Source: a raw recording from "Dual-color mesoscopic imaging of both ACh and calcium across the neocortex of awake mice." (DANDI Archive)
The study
The authors image acetylcholine (ACh) and calcium together across the dorsal neocortex of awake mice, while recording running, pupil and face movement, to relate ACh release to behavioural state and cortical activity.

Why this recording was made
It is one of many sessions (spontaneous, gratings or air puffs), not chosen for what it shows. The adult C57BL/6J mouse, head-fixed on a wheel, expresses both sensors after neonatal viral injection and is imaged through the intact skull. Left panel: ACh3.0 (extracellular ACh). Right: simultaneous jRCaMP1b (neuronal calcium). Each shows both hemispheres, anterior up (the picture may be rotated or mirrored), as haemodynamically corrected dF/F, brighter is higher; midline and surroundings are masked black. Grey scales differ: ACh -1.0 to +1.4%, calcium -1.7 to +3.3%. The clip runs 0 to 59.7 s, 200 frames, 0.3 s apart, each averaging three original frames, filtered and smoothed; single cells are not resolved. No scale recorded. Small gratings (20 degrees, 2 Hz), about 2 s each, start at 3.8 s (50% contrast), 10.9 (20%), 17.9 (5%), 24.9 (10%), 32.0 (20%), 39.0 (2%), 46.0 (20%) and 53.1 (2%). Locomotion: 24.2-34.6 s, 50.1-54.4 s, and 57.0 s to past the end.

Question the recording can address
Do ACh and calcium signals change with gratings or running, where and when, and how do the two compare?

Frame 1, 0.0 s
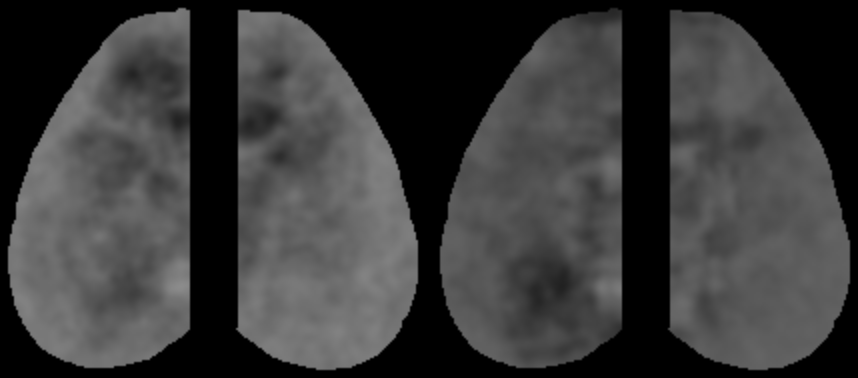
The dorsal cortex of this awake mouse is at rest: the animal is not running and the first grating is still 3.8 s away. Two signals are read from the same tissue. ACh3.0, a modified muscarinic receptor on the cell surface, reports ACh released mainly by axons of basal forebrain cholinergic neurons. jRCaMP1b reports calcium entering active neurons, so here it gives the pooled activity of many cell bodies and processes. In other work, cholinergic axons fire more when a mouse runs or becomes aroused, and ACh then changes how cortical circuits respond. A grating should instead drive visual cortex through retina and thalamus. The recording can therefore separate a local sensory response from a broader change of state.

At this moment ACh is not uniform. It is lowest in patches of medial frontal cortex in both hemispheres, probably secondary motor areas, and a weaker low lies in posterior cortex of one hemisphere, while lateral cortex sits near baseline. Low frontal cholinergic tone would fit a still animal, but one frame cannot show this. Calcium is slightly below baseline over most of the cortex and dips most in that same posterior area, probably in or near visual cortex, with no equal dip on the other side. With no grating on, the shared posterior dip is probably a spontaneous fluctuation, or blood signal that was not fully removed.

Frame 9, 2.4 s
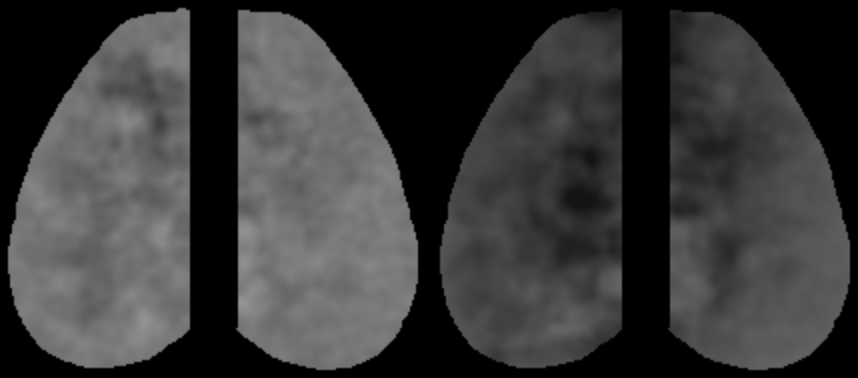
Cortical activity sinks spontaneously over these two seconds, with the mouse still and no grating shown. Calcium falls in medial cortex of both hemispheres, most deeply along medial parietal and probably retrosplenial areas of one hemisphere. It is lowest at about 2.1 s and has only partly recovered by 2.4 s. The posterior dip seen at the start is therefore better read as part of this wider decline than as an event confined to visual cortex. Resting cortex in other work shows similar slow, shared swings in excitability, so many neurons probably fired less together, although imperfect blood correction near midline vessels could add to the patchiness.

ACh behaves differently. Medial frontal ACh stays low in both hemispheres until 2.1 s, then is much closer to baseline at 2.4 s while calcium remains depressed. The two signals are thus not simply copies of each other. Because frontal ACh also varies between neighbouring frames, this rise is not yet evidence of cholinergic release or arousal.

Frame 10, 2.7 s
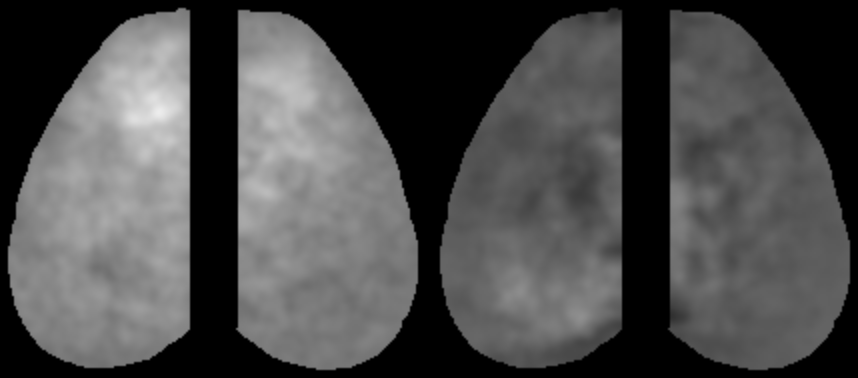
Cholinergic tone probably now rises in frontal cortex while the mouse is still stationary and about a second before the first grating. Within 0.3 s, the medial frontal areas that had held the lowest ACh become the highest in the dorsal cortex, reaching roughly +1%, more strongly in one hemisphere. ACh also moves modestly above baseline across most other areas. This exceeds the earlier frontal recovery, so a burst of firing in basal forebrain axons that supply frontal cortex is plausible. In other mice, brief facial twitches at rest bring sharp ACh rises that are largest in prefrontal cortex (PMC13251989), but no face record is given here, and one frame cannot exclude a fluctuation or imperfect blood correction.

Cortical activity rises in the same 0.3 s, by about 0.8 to 0.9% in medial frontal, medial parietal and posterior areas alike. Because calcium starts from a deep low, frontal and medial parietal neurons reach only about baseline, with a patch near the midline still depressed, and posterior cortex of one hemisphere ends slightly above it. The two signals therefore move together in time; what differs is the map, with ACh rising most frontally and calcium rising more evenly.

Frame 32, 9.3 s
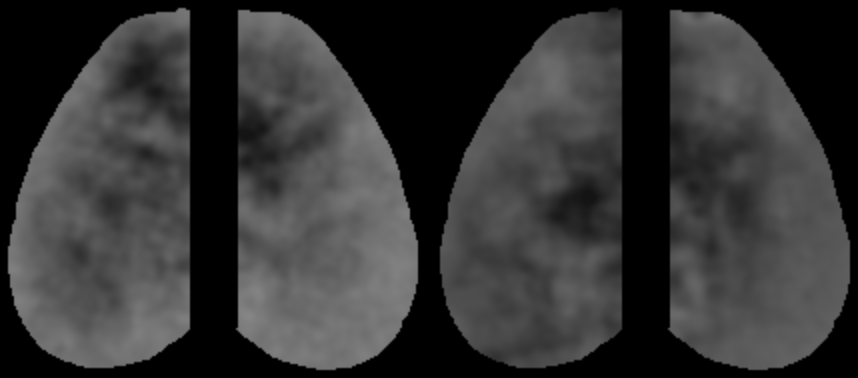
Cholinergic tone and cortical activity rise briefly together during the 50% grating, then both sink while the mouse stays still. The ACh rise at 2.7 s has gone within 0.6 s, so it was a brief pulse, not the start of sustained arousal. Calcium then climbs from 3.9 s, first in frontal and posterior cortex, and at 5.1 s, about 1.3 s into the grating, posterior cortex of one hemisphere peaks about 1.5% above its pre-grating level, as medial frontal ACh reaches about +0.5% in both hemispheres. The posterior peak could be a visual response, but frontal neurons had already peaked at 4.5 s and the simultaneous frontal ACh pulse points to a brief arousal, so the grating is not needed to explain it.

Both signals fall before the grating ends. Posterior calcium in that hemisphere drops to about -1.3% at 6.0 s, is lowest at 6.6 s and has mostly recovered by 7.5 s; post-stimulus suppression or residual blood signal could explain this, though similar lows occurred before any grating. Frontal ACh is about -0.4% by 6.3 s and fluctuates below baseline to about -0.6% at 9.3 s. Basal forebrain axons probably fire little again. By 9.3 s the calcium low is medial parietal, behind the main ACh low.

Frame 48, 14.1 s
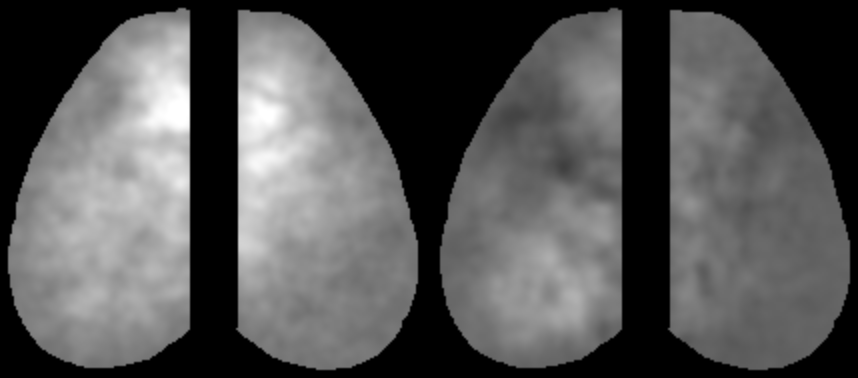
Cholinergic tone in frontal cortex probably jumps at the end of this interval, about a second after the 20% grating ends and with the mouse still not running. Medial frontal ACh is low in both hemispheres through 13.5 s, starts to rise at 13.8 s behind frontal cortex, and by 14.1 s reaches about +1.4% at its peak, with a weaker rise over much of the cortex. The same areas rose at 2.7 s, which fits pulses from basal forebrain axons supplying frontal cortex, perhaps during brief arousal. A weaker, more widespread rise at 10.8 s comes just before the grating and is gone by 11.4 s, so it is not a visual response; such fast reversals could also include residual blood signal.

Cortical activity partly shares this timing. Frontal neurons become more active at 10.2 s while ACh is low, so the two can separate. Posterior calcium in one hemisphere falls early in the grating (11.7 s), recovers by 12.6 s and dips again by 13.2 s. Then calcium rises with the ACh pulse, by about 1.1% in medial frontal and medial parietal cortex and 1.5% posteriorly, while lateral frontal cortex stays lower. A rise this broad fits a brief change of state better than an offset response to the grating.

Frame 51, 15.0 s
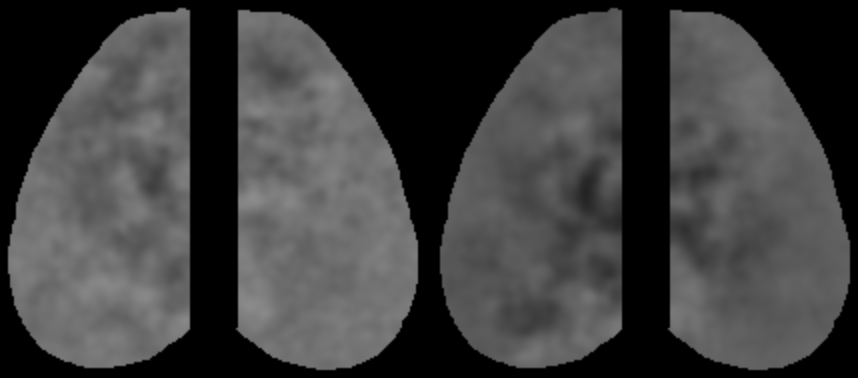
The frontal cholinergic pulse ends about as quickly as it began, with the mouse still not running. Medial frontal ACh shrinks to smaller foci by 14.4 s, nears the level of surrounding cortex by 14.7 s and is slightly below baseline in patches by 15.0 s. Basal forebrain axons probably stopped their burst and acetylcholinesterase cleared the transmitter. However, ACh3.0 itself takes roughly half a second or more to switch off in other work, so a fall this fast may also include residual blood or movement signal.

Cortical activity falls with it. Raised posterior calcium in one hemisphere persists at 14.4 s, has largely gone by 14.7 s, and a local dip replaces it at 15.0 s; medial frontal calcium falls over the same frames and medial parietal calcium deepens in both hemispheres, as in the earlier spontaneous low. Calcium and ACh pass halfway down within about 0.2 s of each other, so one shared change of state could drive both. jRCaMP1b signals halve in about 0.5 s after a stimulus ends in mouse visual cortex (PMC4846379), and posterior calcium loses nearly all its rise in 0.6 s, so reduced firing may not explain all of it. The posterior rise does not last, which gives no support for sustained cholinergic facilitation.

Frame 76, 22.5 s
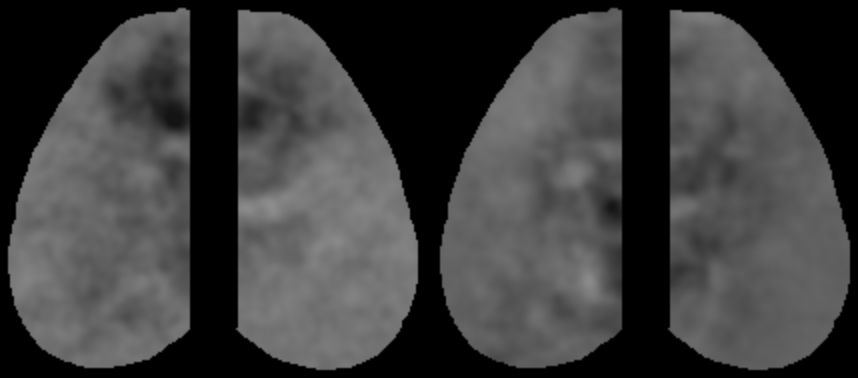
Cholinergic tone in medial frontal cortex settles into a sustained low while the mouse remains still. ACh there is low in both hemispheres by 15.3 s and, apart from a brief partial recovery near 18.3 s, stays the lowest in dorsal cortex. It is deepest at about 20.4 to 21.9 s, when part of one hemisphere reaches the scale floor (-1%), and is already easing at 22.5 s. The low reaches farther back at 16.2 and 20.1 s, but has retreated to frontal cortex by 22.5 s. Basal forebrain axons supplying this region probably fire little during quiet rest, so the earlier pulses look like brief interruptions of this state.

The 5% grating evokes no convincing visual response. Posterior calcium in one hemisphere rises modestly at 18.6 s, but it rose just as far at 17.1 s with no grating, and had dropped again before onset. Both rises include medial frontal neurons beside the ACh low, so local activity can rise without raised ACh. At 16.2 s both signals dip in posterior cortex of the same hemisphere, which could be a shared quiet state or residual blood signal.

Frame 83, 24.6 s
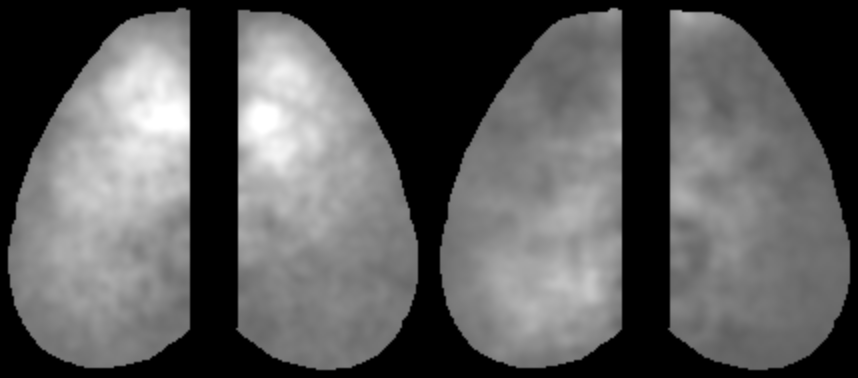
Cholinergic tone rises across dorsal cortex as the mouse starts running at 24.2 s, before the 10% grating, so the grating cannot be the cause. Release probably builds in two steps. ACh climbs behind frontal cortex from 23.1 s, and at 23.7 s, about half a second before the scored run, it surges to about +0.5% over medial cortex of both hemispheres, while a lateral frontal low persists in one. It eases by 24.3 s, then at 24.6 s jumps to about +1.4% at its frontal peaks in both hemispheres. Basal forebrain axons are probably recruited first by arousal or preparatory movement, then more strongly by running; in visual cortex of other mice these axons follow running onset by about 0.5 s on average (PMC11281783), so the early step may belong to movements before the wheel turns. The pupil, averaged over 3 s, doubles from before the run to its start, which supports arousal, although brain movement or blood signal could add to the jump. Pulses this large also occurred at rest, so persistence will be the better test.

Cortical activity rises with both steps, mainly in posterior cortex of one hemisphere (about +1.4% at 24.6 s) and along medial parietal cortex. Medial frontal neurons rise less and lateral frontal neurons hardly at all, so the ACh peak and the calcium peak share timing but not place.

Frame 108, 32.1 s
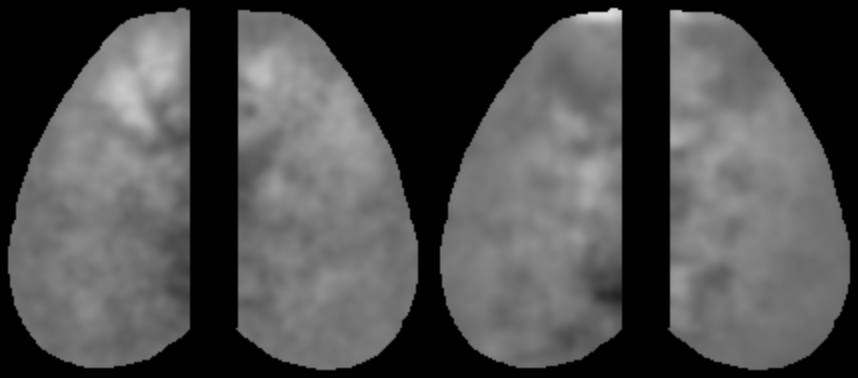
Running onset drives a large burst of cortical activity, and the 10% grating adds nothing that can be separated from it. Calcium in posterior cortex of one hemisphere was rising before the grating, reaches about +2.2% in the frame where it appears (24.9 s) and peaks near +2.8% from 25.2 to 25.8 s. Medial parietal cortex peaks with it in both hemispheres, at 2 to 2.5%; only at 25.5 to 25.8 s is the posterior focus compact. Two further surges follow while the mouse runs with no grating, at 27.0 to 27.3 s and 30.0 s, both mainly medial and almost as strong. Running signals, or arousal, are therefore the simplest drive, although a shifting bright rim at the front edge of the calcium map suggests some brain movement.

Cholinergic tone follows a steadier course. Medial frontal ACh falls from about 1% at the start to about 0.4% by 27 s, then holds between 0.1 and 0.6% through 32.1 s, patchily, while posterior ACh dips slightly below baseline from 26.4 to 27.0 s. Basal forebrain axons to frontal cortex probably keep firing at a lower rate, and the pupil is widest in these seconds. ACh stays highest frontally even when calcium peaks behind it. At 32.1 s the 20% grating has barely begun.

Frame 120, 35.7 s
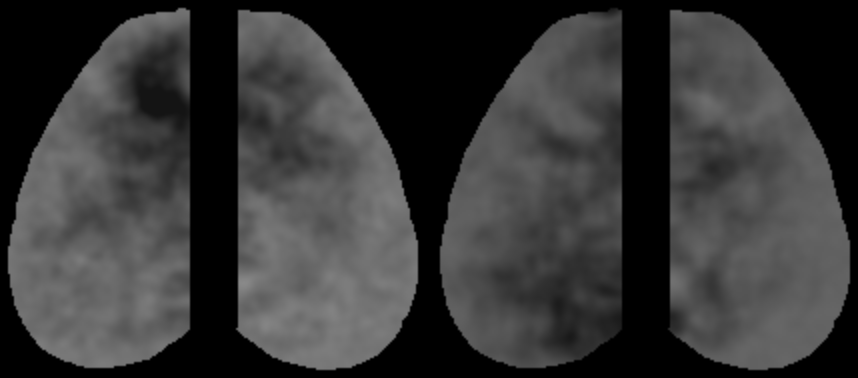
As running fades, cortical activity falls first and frontal cholinergic tone follows. The bout is scored to 34.6 s, but mean wheel speed drops from 6.9 cm/s (30 to 33 s) to 0.3 cm/s (33 to 36 s). Posterior calcium in one hemisphere and medial calcium on both sides fall by 33.3 s, while medial frontal ACh stays raised and is strong again at 34.5 s, so running-related release did persist, with fluctuations, for more than a second after activity dropped. ACh then nears baseline by 35.1 s, and by 35.7 s medial frontal cortex in one hemisphere reaches the scale floor, about -1%, with a weaker low opposite. Neurons probably lose running drive as the animal slows, whereas basal forebrain axons supplying frontal cortex probably cut their firing only as movement ends; the undershoot and its speed suggest some residual blood or movement signal.

Calcium takes a second step down after the stop. By 35.1 s it is deeply low across posterior cortex of one hemisphere and along both medial sides, and has eased only slightly by 35.7 s as frontal ACh bottoms out.

During the 20% grating, calcium rises modestly at 32.4 s in medial parietal and posterior cortex, within 0.4 s of onset, and is falling by 33.3 s with the grating still on. This is smaller than the running surges and gives no clear visual response.

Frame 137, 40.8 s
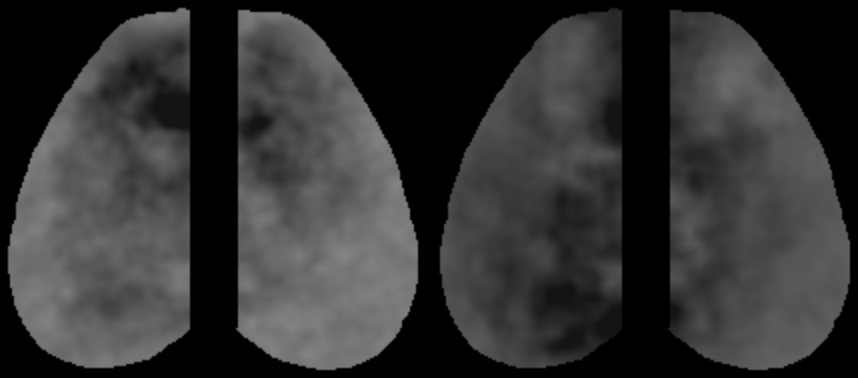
Cholinergic tone in medial frontal cortex stays very low for the five seconds after running, so the low at 35.7 s was not just a momentary undershoot. ACh remains near the scale floor, about -1%, in one hemisphere, with a weaker low opposite, while lateral and most posterior cortex stay near baseline. Basal forebrain axons supplying frontal cortex probably fire little as the mouse returns to rest. The low is deeper than before the run, so slow blood-volume changes after running may add to it.

Cortical activity also stays depressed: the calcium recovery at 35.7 s did not last. Calcium falls again across posterior cortex of one hemisphere and both medial sides by 37.5 s, eases by 39.0 s and drops again at 39.9 s, as the frontal ACh low widens. The two signals now dip together, though deepest in different areas, which fits a shared quiet state or residual blood signal.

The 2% grating evokes no visual rise; the dip after its onset resembles the one at 37.5 s, when none was shown.

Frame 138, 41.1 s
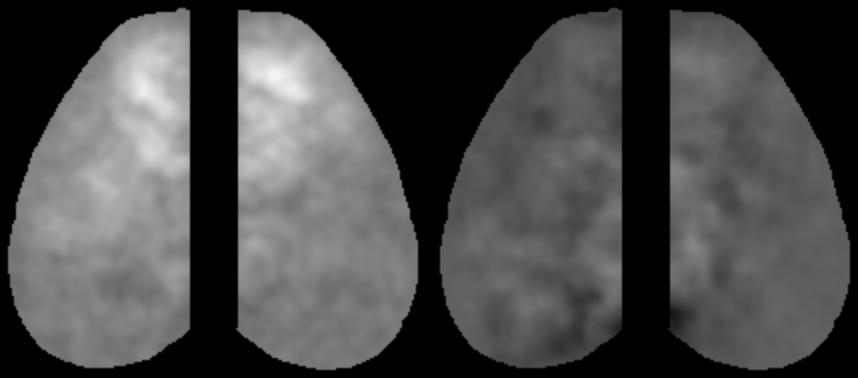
Cholinergic tone in frontal cortex probably jumps again without running, ending the low that followed the run. Within 0.3 s, medial frontal ACh goes from about -0.8% to +0.7% on average in both hemispheres, with foci swinging from -1% to above +1%, while the rise weakens toward posterior cortex. A synchronous burst in basal forebrain axons supplying frontal cortex fits this, as for the resting pulses at 2.7 and 14.1 s, perhaps with a brief arousal or facial movement; the 3 s pupil averages show no clear dilation but could miss a short one. Slow blood-volume change alone cannot explain so abrupt an end to the low, but a swing this large in one frame may include fast movement or residual blood signal. The 2% grating has just gone off, yet the frontal location and the similar pulse before any grating argue against a visual response.

Cortical activity jumps in the same frame, by about 0.7% in medial frontal cortex and 0.9% in medial parietal and posterior cortex. Because it starts from the deep low after the run, it only returns to about baseline, and small posterior medial lows persist. ACh and calcium thus change together, but ACh changes most frontally and calcium somewhat more behind it.

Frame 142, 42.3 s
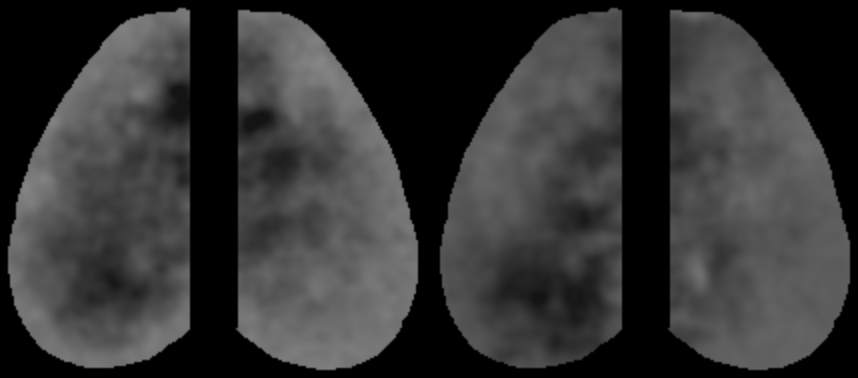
The frontal cholinergic pulse ends within about a second, and cortical activity collapses with it, reaching its low slightly before ACh does, with the mouse still not running. Medial frontal ACh stays high in both hemispheres at 41.4 s, shrinks to a focus in one by 41.7 s, and by 42.3 s falls to about -1% beside the midline on both sides. Basal forebrain axons probably stopped their burst, as after 14.1 s, so this pulse also looks like a brief interruption of rest rather than a lasting change of state.

Calcium rises slightly along medial parietal cortex at 41.4 s, begins to fall at 41.7 s together with frontal ACh, and by 42.0 s plunges to the scale floor in posterior cortex of one hemisphere, easing at 42.3 s. ACh dips in that same posterior area one frame later, at 42.3 s. The two falls start together and only their lows differ, so the lag may reflect sensor switch-off rather than a neural order. A shared fall in drive is possible, but the overlap and speed also fit residual blood signal. The drop follows the 2% grating's end by about a second, yet similar dips occurred without gratings.

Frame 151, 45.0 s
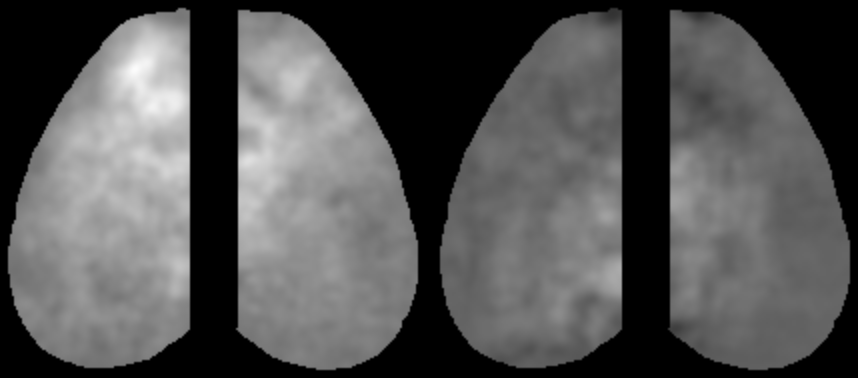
Cholinergic tone probably surges again at rest, about a second before the next grating, and spreads farther back than the pulse at 41.1 s. ACh first recovers unevenly: anterior frontal areas rise above baseline at 42.6 s while foci beside the midline stay low, and one anterior focus persists at 43.2 s. Tone sinks again by 44.4 s, then by 45.0 s reaches about +1.4% at its peak frontally in one hemisphere, with weaker rises opposite and along medial cortex. The pulse at 14.1 s was at least as wide, so resting pulses vary in reach; synchronous firing across several basal forebrain groups could explain the wider ones, perhaps during unseen arousal. The low foci return to the same medial frontal sites, which fits a fixed cortical territory but also residual vessel signal.

Cortical activity partly follows. Posterior calcium in one hemisphere recovers, dips again at 44.4 s together with ACh, then medial parietal and probably retrosplenial calcium rises in both hemispheres by 45.0 s, with posterior cortex of one hemisphere joining in. Medial frontal calcium rises less and stays just below baseline, so the signals share timing more than location. No grating is on, so this is spontaneous, not visual.

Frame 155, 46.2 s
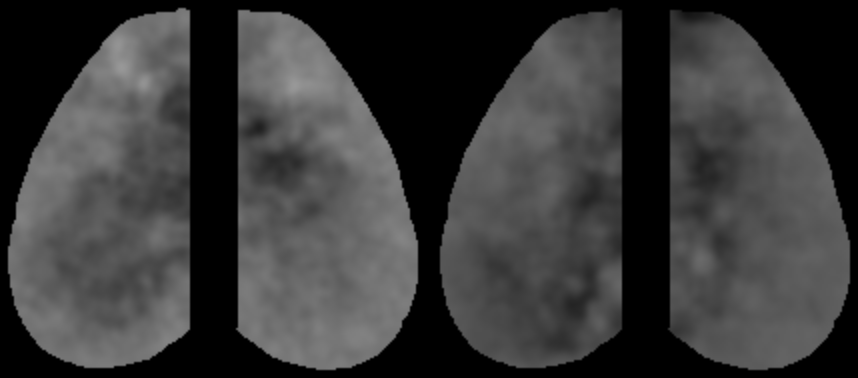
The cholinergic surge is over within about 0.3 s, and cortical activity falls with it, again with the mouse still. Frontal ACh is only modestly raised by 45.3 s, so basal forebrain axons probably fired another brief burst rather than starting a lasting arousal. Clearance then looks uneven: anterior frontal cortex stays slightly raised to 45.9 s, while ACh by 46.2 s sinks below baseline in medial cortex of both hemispheres and posterior cortex of one.

Calcium in that posterior area begins falling at 45.3 s, in the same frame as ACh, is lowest at 45.6-45.9 s and is recovering by 46.2 s, when medial lows remain on both sides. The two signals turn down together and only the deepest ACh low comes later. Slow ACh3.0 switch-off could add to that lag, and blood volume rising after the 45.0 s activity could also darken the ACh signal.

The decline starts before the 20% grating at 46.0 s, so the grating did not cause it, and no visual response has appeared yet.

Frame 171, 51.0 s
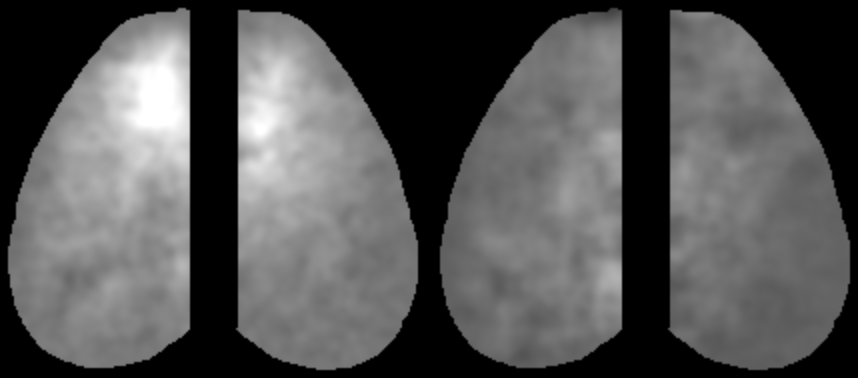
Cholinergic tone surges in frontal cortex as the mouse starts its second run. At onset (50.1 s) ACh is only modestly raised, mainly in one frontal area; by 50.7 s it has jumped in both hemispheres, and by 51.0 s its medial frontal peaks reach about +1.4%, more broadly in one, with weaker rises behind. Basal forebrain axons are probably recruited about half a second after running starts, unlike the first bout, where a broad rise came first; a lag like this matches cholinergic axons in visual cortex of other mice (PMC11281783). Since resting pulses reach the same size, persistence again matters.

Cortical activity has a different course. Posterior calcium in one hemisphere rises at 49.2 to 49.5 s, before running, but has faded by 50.1 s; at 51.0 s medial cortex, frontal and parietal alike, is only modestly active.

During the 20% grating, calcium rises from 47.1 s and peaks at 47.4 s at about +0.6% in medial parietal and posterior cortex, chiefly of one hemisphere. This could be visual, but it fades before the grating ends, frontal calcium rises too, and ACh rises broadly at the same moment, so a brief shared change of state is equally likely. At 48.6 s both signals dip together, overlapping in posterior cortex of one hemisphere, fitting a shared quiet state or residual blood signal.

